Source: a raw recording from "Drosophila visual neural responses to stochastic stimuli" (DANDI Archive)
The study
The authors image neurons of the motion-detection circuit in the optic lobe of living fruit flies viewing visual stimuli. They alter ion channel expression in single cell types to ask how the timing of excitatory and inhibitory inputs relates to the speed tuning of the direction-selective T4 and T5 cells.

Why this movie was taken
It is one of many recordings, collected to measure the visual responses of individual cell types with and without such manipulations. This is a control female (Tm3_ArcLD, no manipulation listed); other Tm3 flies carry RNAi against the calcium channel cacophony. Tm3 neurons, excitatory medulla inputs to T4, express the voltage indicator ArcLight, which dims slightly on depolarisation. One grey panel shows two-photon fluorescence (930 nm excitation). The clip is an excerpt (raw frames 8506-9285 of 10060), 4 raw frames averaged per movie frame, about 0.31 s apart, 0 to 59.69 s at the stated 13 Hz (the series header says 3 Hz, taken to be an error). Light smoothing, fixed contrast, gamma 0.8, enlarged 2x; apparently already motion-corrected, so black margins and jumps may occur. Bleaching is not corrected. The stimulus shown, its times, the scale and the orientation are not recorded. Voltage signals may be too small to see; horizontal stripes or uniform flicker are probably stray stimulus light.

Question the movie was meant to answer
How does the membrane voltage of Tm3 neurons in a control fly vary over time during visual stimulation?

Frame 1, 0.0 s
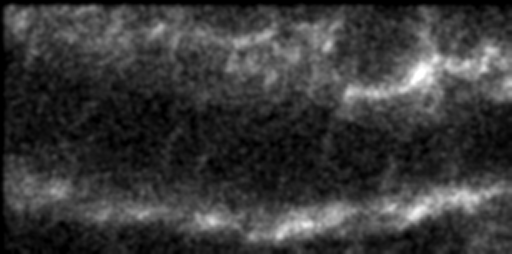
Tm3 neurons relay brightness increases to the motion detectors. From other work, each columnar Tm3 cell gathers input in the outer medulla, largely from L1, and sends its axon through the inner medulla (M9/M10) on to the lobula. Light hyperpolarises L1, which releases less inhibitory glutamate, so Tm3 depolarises; its cholinergic output in M10 then excites T4 dendrites. T4 compares this excitation with differently timed inputs, so Tm3 kinetics help set its speed tuning.

Here the Tm3 population is labelled in two strata, a broad patchy one and a thinner, more continuous one, separated by a gap where the cells make few branches and only faint strands, probably axons, cross. The thin stratum is probably the M9/M10 terminals and the patchy one the outer-medulla arbors, though without a recorded orientation this is inference. The brightest stretch of the patchy stratum probably reflects dense membrane or strong ArcLight expression rather than activity.

Resting brightness mostly reports how much indicator membrane lies in the plane, so this frame cannot show whether the cells are depolarised. The test is whether a stratum dims and recovers as the fly views stimuli; 0.31 s averaging will blunt fast responses.

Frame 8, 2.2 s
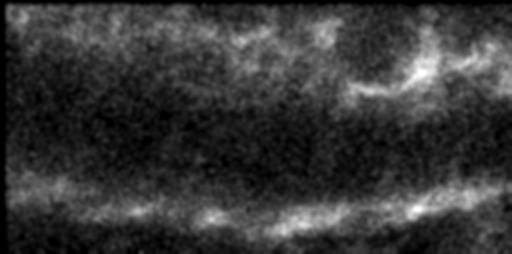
The Tm3 neurons hold no visibly different membrane potential across these two seconds: both strata, including the brightest stretch of arbor, keep about the same ArcLight brightness, with only frame-to-frame flicker of a few percent. This does not mean the cells are silent. In other work Tm3 responses to light steps are transient (PMC6845231), so a brief or weak depolarisation could be lost in the noise here.

The thin processes crossing the gap look stronger in some frames than others and are nearly lost at 2.2 s, but averaged over these frames each is present at the same site. They carry so little labelled membrane that photon noise alone can hide them in a single frame, so their flicker reports neither voltage nor, by itself, movement. Their fixed sites and common course from one stratum toward the other support reading them as axons.

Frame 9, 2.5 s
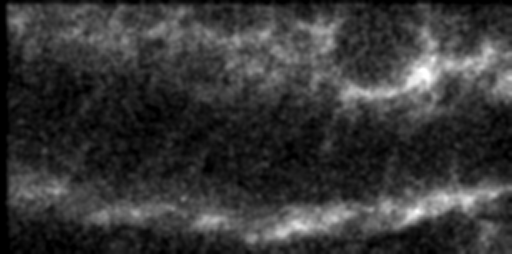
The Tm3 neurons again show no voltage change that can be separated from movement. In the third of a second since the last frame, the brightest outer arbor keeps its peak ArcLight signal but changes outline: its core is more compact, the limb beside it is more diffuse, and a small unlabelled gap opens beneath it. Depolarisation should dim the same membrane without redrawing its shape, so a slightly different slice through the arbor is the better explanation.

The other parts of the cells agree. The separate bright spots in the presumed terminal stratum run together into longer streaks, and faint processes reappear in the gap, mostly near that stratum. Both ends of the cells changing texture at once, with neither clearly dimming, points to the tissue shifting as a whole, probably partly in depth. A few-percent Tm3 response could still be hidden beneath this.

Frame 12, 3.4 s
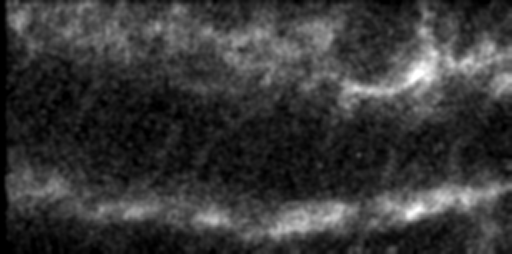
The Tm3 neurons still show no depolarisation that stands out: over this 0.9 s neither the outer arbors nor the presumed terminals dim together and recover, and the brightest arbor keeps its strong ArcLight signal throughout.

What changes is the slice through the cells. The arbor branches bordering the rounded unlabelled space are redrawn most at about 2.8 s and stay altered at 3.4 s, while the terminal stratum separates more clearly into patches. A change that persists over several frames and alters shape without a general loss of signal fits a small shift in depth better than a voltage response. The unlabelled space might be a trachea or another cell excluding Tm3 branches. The terminal patches could be groups of columnar endings, but this plane cannot resolve single cells. Two faint processes near the terminals fade and return at the same sites, but they are so dim that noise alone could do this.

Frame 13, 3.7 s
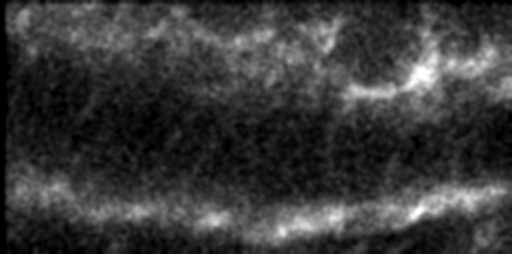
The Tm3 neurons show no dimming in this third of a second. The presumed terminals instead gain ArcLight signal, about 10% above their value at 3.4 s, while the arbor stratum as a whole stays level and only the core of the brightest arbor gains, becoming broader. Hyperpolarisation would brighten ArcLight, but this is a single frame, and the branches around the unlabelled space are still returning from the shift of the last second, so noise or the changing slice could contribute as much as voltage.

Tm3 cells are columnar and retinotopic, so a patterned stimulus could depolarise some columns and leave their neighbours at rest or hyperpolarised, whereas a full-field brightness change should move all columns together. Either way, a convincing response would be dimming without a change of shape, repeated in step with the stimulus, whose timing we lack.

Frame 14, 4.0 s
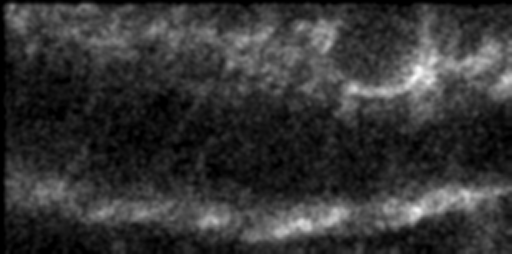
The Tm3 neurons now dim as a population, the first change in this movie that looks like depolarisation. Within a third of a second, ArcLight falls by about 6% in the arbor stratum and 9% in the presumed terminals relative to the preceding two seconds, and further from the bright frame at 3.7 s. The loss is not confined to the core of the brightest arbor: the limb, the next patch along the stratum and most of the terminal stratum all weaken together.

Dimming shared by both ends of the cells, across the columns in view, is what a full-field rise in brightness would produce, because every column would depolarise at once. The outline of the core also looks different, but single-frame noise could account for much of that. The shift seen over the last second is ending as the dimming begins, so movement cannot yet be excluded, and the stimulus is unrecorded. A return of brightness, and a repeat with the anatomy unchanged, would settle it.

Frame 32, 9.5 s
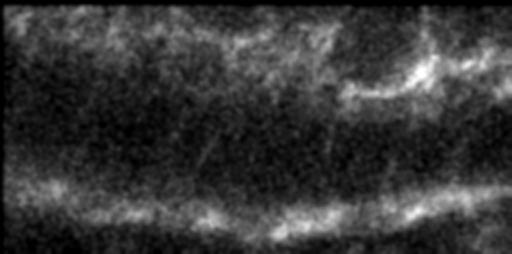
The Tm3 neurons repolarise after the dimming at 4.0 s. ArcLight stays low in both strata until about 4.6 s, roughly 5 to 8% below average, and has largely recovered by 5.5 to 6.2 s. A sudden population-wide loss followed by recovery over one to two seconds fits a transient Tm3 depolarisation. In other work Tm3 calcium also responds transiently to 5 s full-field light flashes (PMC6845231). From about 9 s both strata are slightly brighter still, as expected if the cells become a little more negative, perhaps after the light falls, though the gain is only a few percent.

Thin processes cross parts of the gap at a few recurring sites, leaning the same way, as expected of neighbouring columnar axons. In single frames one or another looks crisp, such as the mid-gap one at 9.5 s. These differences are within what noise does to such faint processes, so they do not show axons moving through the plane.

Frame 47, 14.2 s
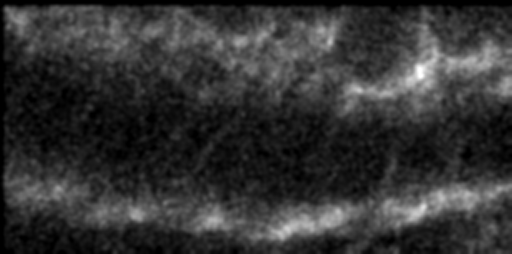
The Tm3 neurons depolarise together a second time. Both strata hold a slightly raised ArcLight brightness until 13.8 s, then in a single frame the arbors lose about 8% and the presumed terminals about 11% relative to the preceding two seconds. The core of the brightest arbor, its limb and the next patch along the stratum all weaken, and they do so together with the terminals. The onset comes 10.1 s after the one at 4.0 s and is just as abrupt, which points to a repeated stimulus driving all the columns, probably a step of brightness, rather than to chance movement. The strata stay in place across the drop.

The core looks more compact in this frame, but a dimmer patch near the noise will do that, and the remaining arbor keeps its form.

The presumed axons stay at their sites throughout, including the short process leading from the terminals and the mid-gap one. Their differing strength from frame to frame is no more than noise.

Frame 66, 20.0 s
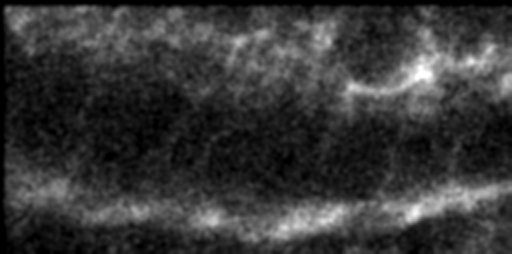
The Tm3 neurons recover from their second depolarisation. ArcLight is lowest at 14.5 s, when both strata are 7 to 10% below average, and much of the loss has returned by 15.1 s, sooner in the terminals than in the arbors. The arbors then remain a few percent low until about 17 s. This repeats the course after 4.0 s: an abrupt drop, a fast partial recovery and a slower return, as expected of a transient response that adapts while the stimulus lasts. Both strata edge upward again from about 18.8 s, roughly five seconds after the drop, which would fit the end of a light step, although the gain is small.

The core of the brightest arbor regains its signal along with everything else. Its varying outline and the varying strength of the two presumed axons nearest the terminals show no trend that outlasts a frame, so they report noise rather than a changed slice.

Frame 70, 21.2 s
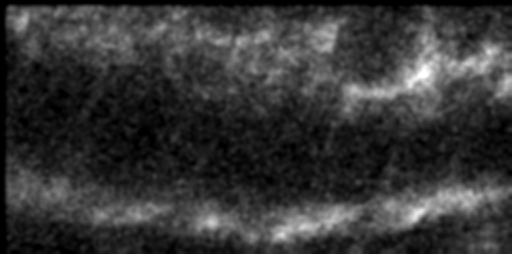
The Tm3 neurons keep a steady membrane voltage over this 1.2 s: both strata hold their ArcLight brightness at or slightly above average, fully recovered from the dimming at 14.2 s, and the core of the brightest arbor stays bright. The limb looks patchier in the last frame without any loss of signal, which noise alone can produce.

One presumed axon is more informative. A thin process leaves the arbor stratum just below the far end of the limb and is clear at 20.6 s, when it appears to join the arbor. Strands now meet each stratum from the gap, as expected of Tm3 axons linking outer-medulla arbors to M9/M10. No single one can be followed across in a single frame, because the processes are faint and probably run obliquely to the plane.

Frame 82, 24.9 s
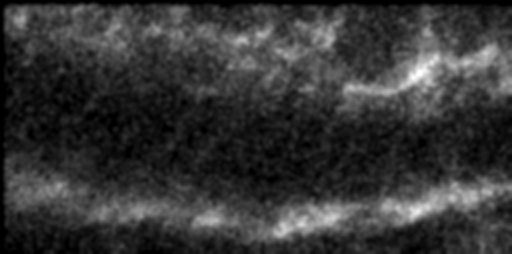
The Tm3 neurons depolarise together a third time, 9.8 s after the second. Both strata are bright at 22.8 s, then at 24.0 s ArcLight falls by about 6% in the arbors and 11% in the terminals relative to the preceding two seconds; both are low again at 24.6 s and the terminals have recovered by 24.9 s. Averaged over the first 1.2 s the loss is about 5 to 6%, slightly smaller than before. The terminal patches hold their positions, so the dimming happens in place. Onsets spaced by ten seconds make a periodic stimulus, rather than movement, the best explanation.

The fainter branch zone on the gap side of the core persists throughout. It probably holds finer or slightly out-of-focus arbor branches, since Tm3 cells are known to branch at several depths in the outer medulla. The presumed axons are hard to see at 24.9 s, as noise often makes them in one frame, and they remain at their usual sites in the average.

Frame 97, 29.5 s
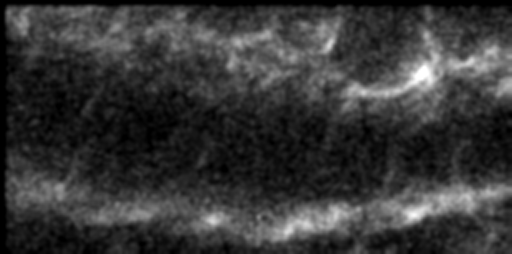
The Tm3 neurons return slowly from their third dimming. Both strata remain a few percent below average for most of 25 to 28.5 s, then reach average or slightly above by 28.9 to 29.5 s, again about five seconds after the drop. The same two-stage return followed the earlier responses: a partial recovery while the stimulus presumably lasts, then a small further brightening, perhaps when it ends.

The presumed axons are well seen at 29.5 s, with thin processes at several sites along the gap and another, below the limb, clear at 28.9 s. Far from the bright arbor two segments are visible, one leaving each stratum. They lean the same way but are offset sideways, so they are probably parts of two neighbouring columnar axons rather than one continuous process. Fine branches flank both sides of the unlabelled space, as expected of branches skirting an obstacle.

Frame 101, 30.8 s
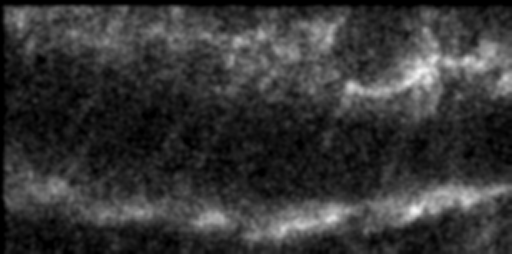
The Tm3 neurons stay near their resting brightness over these 1.3 s. Both strata dip slightly at 29.8 s and are above average at 30.5 s, a single-frame flicker of a few percent, and nothing here resembles the abrupt, shared and lasting drops at 4.0, 14.2 and 24.0 s. The core of the brightest arbor loses its sharp ArcLight peak, regains it and looks more diffuse at 30.8 s. Since none of these forms outlasts a frame or two, noise explains them without a depolarisation or a changed slice. The terminal stratum keeps its patches.

The presumed axons weaken from one frame to the next and faint traces of both far segments are back by 30.8 s at the same sites. This supports fixed anatomy, and their sideways offset still suggests two neighbouring axons.

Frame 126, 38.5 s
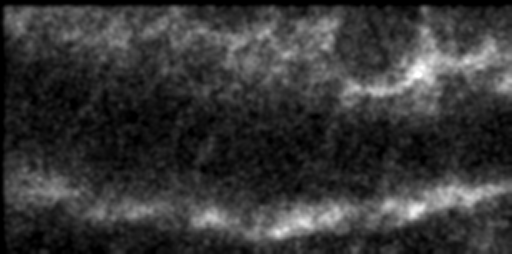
The Tm3 neurons give a fourth, weaker response. Both strata are above average from 31 to 33.5 s, then sink from 33.8 s and remain about 4% lower until 35.1 s, with a recovery by about 35.4 to 35.7 s. The onset comes about ten seconds after the one at 24.0 s, on the same schedule as the earlier dimmings, so it is probably another depolarisation to the same repeated stimulus. It is about half the size of the first two and less abrupt, perhaps because of adaptation or noise. The core of the brightest arbor dims by a similar fraction.

The mid-gap process I treated as one axon is probably two parallel neighbours. Both are visible at 33.2 s, one stronger at 36.0 s and the other at 37.2 s. Both keep constant sites, and their alternation is no more than noise in faint processes. The pair fits axons of adjacent columns.

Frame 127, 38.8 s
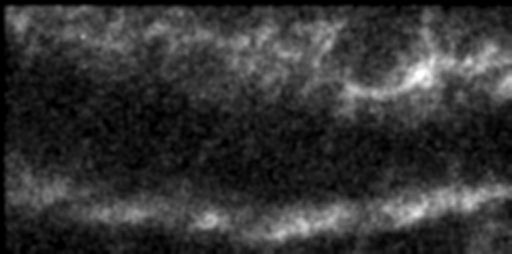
The Tm3 neurons show no clear shared voltage change in this third of a second. The presumed terminals lose about 9% of their ArcLight signal from 38.5 s, the direction depolarisation would take, and several patches lose their sharpest peaks. The arbor stratum and the brightest core stay level, whereas the earlier responses at 4.0, 14.2 and 24.0 s dimmed both ends of the cells together. A single-frame loss in one stratum is therefore weak evidence for a response, and it falls about five seconds after the fourth dimming, not on the ten-second schedule. Noise or a brief vertical jitter of the thin terminal stratum could explain it.

The arbor stratum curves around the unlabelled space, with the limb forming a smooth cup beneath it and a thin oblique branch along its far flank, so Tm3 branches border much of its edge. This supports branches skirting an obstacle such as a trachea or another cell, though its identity remains a guess.

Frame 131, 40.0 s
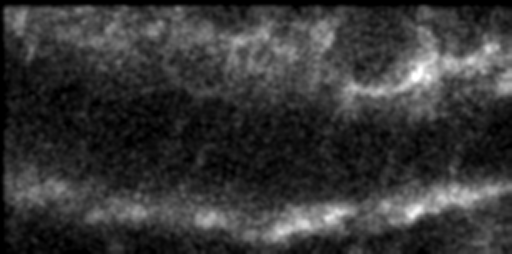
The Tm3 neurons show no clear voltage response over these 1.2 s. The presumed terminals are back to their usual ArcLight brightness by 39.1 s, so their loss at 38.8 s lasted one frame, and the arbor stratum never dimmed with them. Both strata then stay within a few percent of average. Individual terminal patches regain their sharp peaks at slightly different moments, which noise in small patches would produce without columns repolarising at different times.

The two parallel mid-gap processes are both visible at 39.1 s, at their old sites, and a short process rising from the terminals nearer the bright arbor is clear at 40.0 s. Seeing both members of the pair together again strengthens the reading of neighbouring columnar axons.

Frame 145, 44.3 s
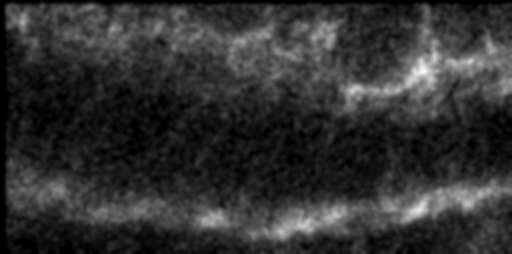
The Tm3 neurons depolarise together again at 44.3 s. Both strata lie near or above average until 44.0 s, with the terminals brightening to about 8% above it at 43.7 s; then in one frame ArcLight falls by about 10% in the arbors and 13% in the terminals relative to the preceding two seconds. This is the deepest single-frame loss in both strata so far and arrives about ten seconds after the fourth response, so the weakened core of the brightest arbor is part of a population response. Its broken-up look is expected of a dimmer arbor in a noisy frame.

A separate, slower change is seen between about 41.5 and 42.8 s, when the branches around the unlabelled space are slightly redrawn while the strata keep their brightness. That is probably a brief shift of the tissue, a weaker version of the one near 2.8 s. The parallel mid-gap processes are clear at 43.7 s, again as a pair with a common lean.

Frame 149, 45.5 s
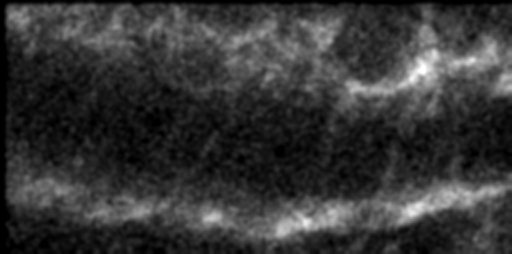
The Tm3 neurons repolarise. After the drop at 44.3 s, ArcLight climbs back in both strata through 44.6 and 44.9 s and is at its average by 45.5 s, so the response lasts about one second. The core of the brightest arbor follows the same course, a little more slowly, and its differing outline in each frame adds nothing that noise would not. The graded, shared recovery of arbors and terminals, with both strata in place, again fits a transient depolarisation rather than a shifting slice.

The presumed axons are faint while the population is dim, and by 45.2 s a mid-gap process and two rising from the terminals are visible at their old sites. Axons should share the depolarisation, but a change of this size in such thin processes cannot be separated from noise.

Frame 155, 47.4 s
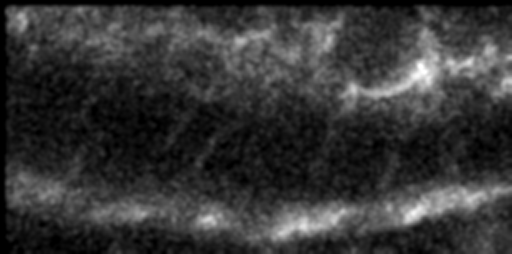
The Tm3 neurons rest between responses: over these 1.9 s both strata keep their ArcLight brightness within about 3% of average, fully recovered from the dimming at 44.3 s, and the terminal patches stay in place. The bright arbor's core varies in outline from frame to frame without a lasting change in signal.

The presumed axons are visible at their usual sites. Near the bright arbor, the process rising from the terminals and the one below the limb can both be traced at 47.1 s, and the parallel mid-gap pair is clearest at 47.4 s, when one member reaches farther toward the arbor stratum. This supports the pair being neighbouring columnar axons running obliquely through the plane, although neither can be followed from arbor to terminals in these frames.

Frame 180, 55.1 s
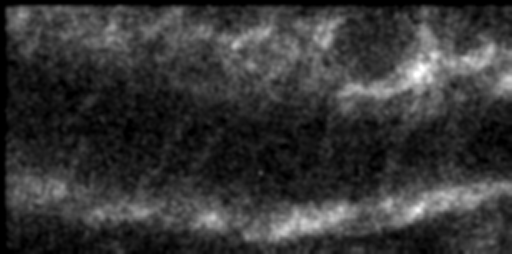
The Tm3 neurons depolarise together a sixth time at 54.2 s, about ten seconds after the fifth. Both strata are slightly above average from 50.5 to 53.5 s; at 54.2 s ArcLight falls by about 7% in the arbors and 10% in the terminals relative to the preceding two seconds, stays low at 54.5 s and has nearly recovered by 55.1 s. The core of the brightest arbor reaches its low one frame later, at 54.5 s. The same abrupt, shared, short-lived loss on the same schedule is strong evidence for a stimulus-locked voltage response. A weaker dip at 49.2 s involves mainly the arbors for one frame and is probably noise.

The presumed axons add some anatomy. Near the bright arbor, two neighbouring processes rise from the terminals and are clear together at 52.6 s, and at 53.8 s the one nearer the limb can be traced, faintly, toward the fine branches beneath the core. The parallel mid-gap pair is also visible then.

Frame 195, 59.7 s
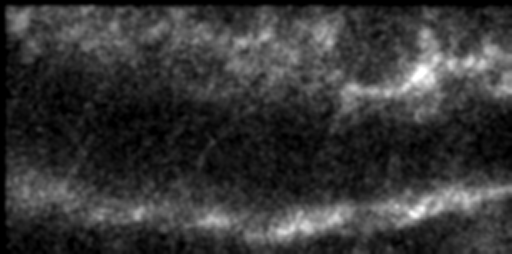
The Tm3 neurons finish the minute close to their starting voltage. Both strata have recovered from the dimming at 54.2 s and stay within a few percent of average, except around 57.8 s, when arbors, terminals and the brightest core all dip by about 6%; the arbors return over about a second. This has the form of a weak response but falls 3.7 s after the last one, off the ten-second schedule, so its cause is unclear. The bright arbor's limb keeps its curved course around the unlabelled space.

The presumed axons remain at fixed sites. Far from the bright arbor, the two offset segments are visible at 56.6 s alongside the mid-gap pair, as expected of neighbouring columnar axons.

The minute therefore holds stable anatomy with a repeated signal on top: six brief dimmings, about ten seconds apart, shared by arbors and terminals, which probably report population-wide Tm3 depolarisations. Differences between columns are too small to judge by eye.

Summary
Tm3 neurons carry brightness-increase signals from the outer medulla to T4. From other work, light hyperpolarises L1, less inhibitory glutamate is released, and Tm3 depolarises (PMC6845231), exciting T4 dendrites in M10. ArcLight should dim slightly as this happens.

In this fly, Tm3 membrane forms a patchy stratum, probably outer-medulla arbors, and a thinner one, probably M9/M10 terminals; thin processes, probably axons, cross the gap. Both strata dim abruptly and together at about 4.0, 14.2, 24.0, 33.8 (weakest), 44.3 and 54.2 s, then recover mostly within one to two seconds. Averaged over the first 1.2 s the loss is about 4 to 7% in arbors and 4 to 9% in terminals. Both strata stay in place and the anatomy is unchanged on average before and after, so a repeated Tm3 depolarisation explains this better than movement. Small tissue shifts do occur, chiefly around 2.5 to 3.7 s and more weakly around 41.5 to 42.8 s. Brightness loss over the minute is only about 1 to 2%.

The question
Tm3 voltage varies as brief, population-wide depolarisations about every ten seconds, each an abrupt ArcLight loss that decays quickly to a smaller one. About five seconds after onset both strata brighten by a further 2% or so. This course would fit five seconds of light alternating with five of dark, and in other work Tm3 calcium responds transiently to 5 s full-field flashes (PMC6845231). That is an inference, because the stimulus and its times are not recorded.

The main alternative is a periodic change in laser or detector, which would dim everything. The terminals usually dim more than the arbors, and some stretches of arbor more than others, which argues against it without excluding it. Of the study's other Tm3 clips examined, three from cacophony-RNAi flies also show dimmings about ten seconds apart for at least part of the clip; two other controls show none clearly. Differences between columns and events faster than 0.31 s remain unresolved.

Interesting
1. The terminals lose slightly more ArcLight signal than the arbors in most responses, by about 1 percentage point on average. This could reflect voltage differences along the cell, or less unresponsive background in the thin stratum. The difference is modest. Column-by-column traces aligned to the stimulus would test it.

2. Tm3 branches curve around a rounded unlabelled space beside the brightest arbor throughout. A trachea or another cell may exclude them. The space is secure, its identity a guess. A membrane or tracheal counterstain and a z-stack would test this.

3. The thin processes persist at fixed sites with a common lean, and their flicker in single frames is no more than noise. Averaged over the minute, one of the mid-gap pair can be traced, faintly in places, from arbor stratum to terminals, and two far segments run side by side rather than end to end. They are probably axons of neighbouring columns crossing the plane obliquely. Sparse labelling with a z-stack would trace them.

4. The terminal stratum keeps the same bright patches all minute. They could be groups of columnar endings, denser membrane or uneven ArcLight expression. A second membrane marker and receptive-field mapping of each patch would separate these.

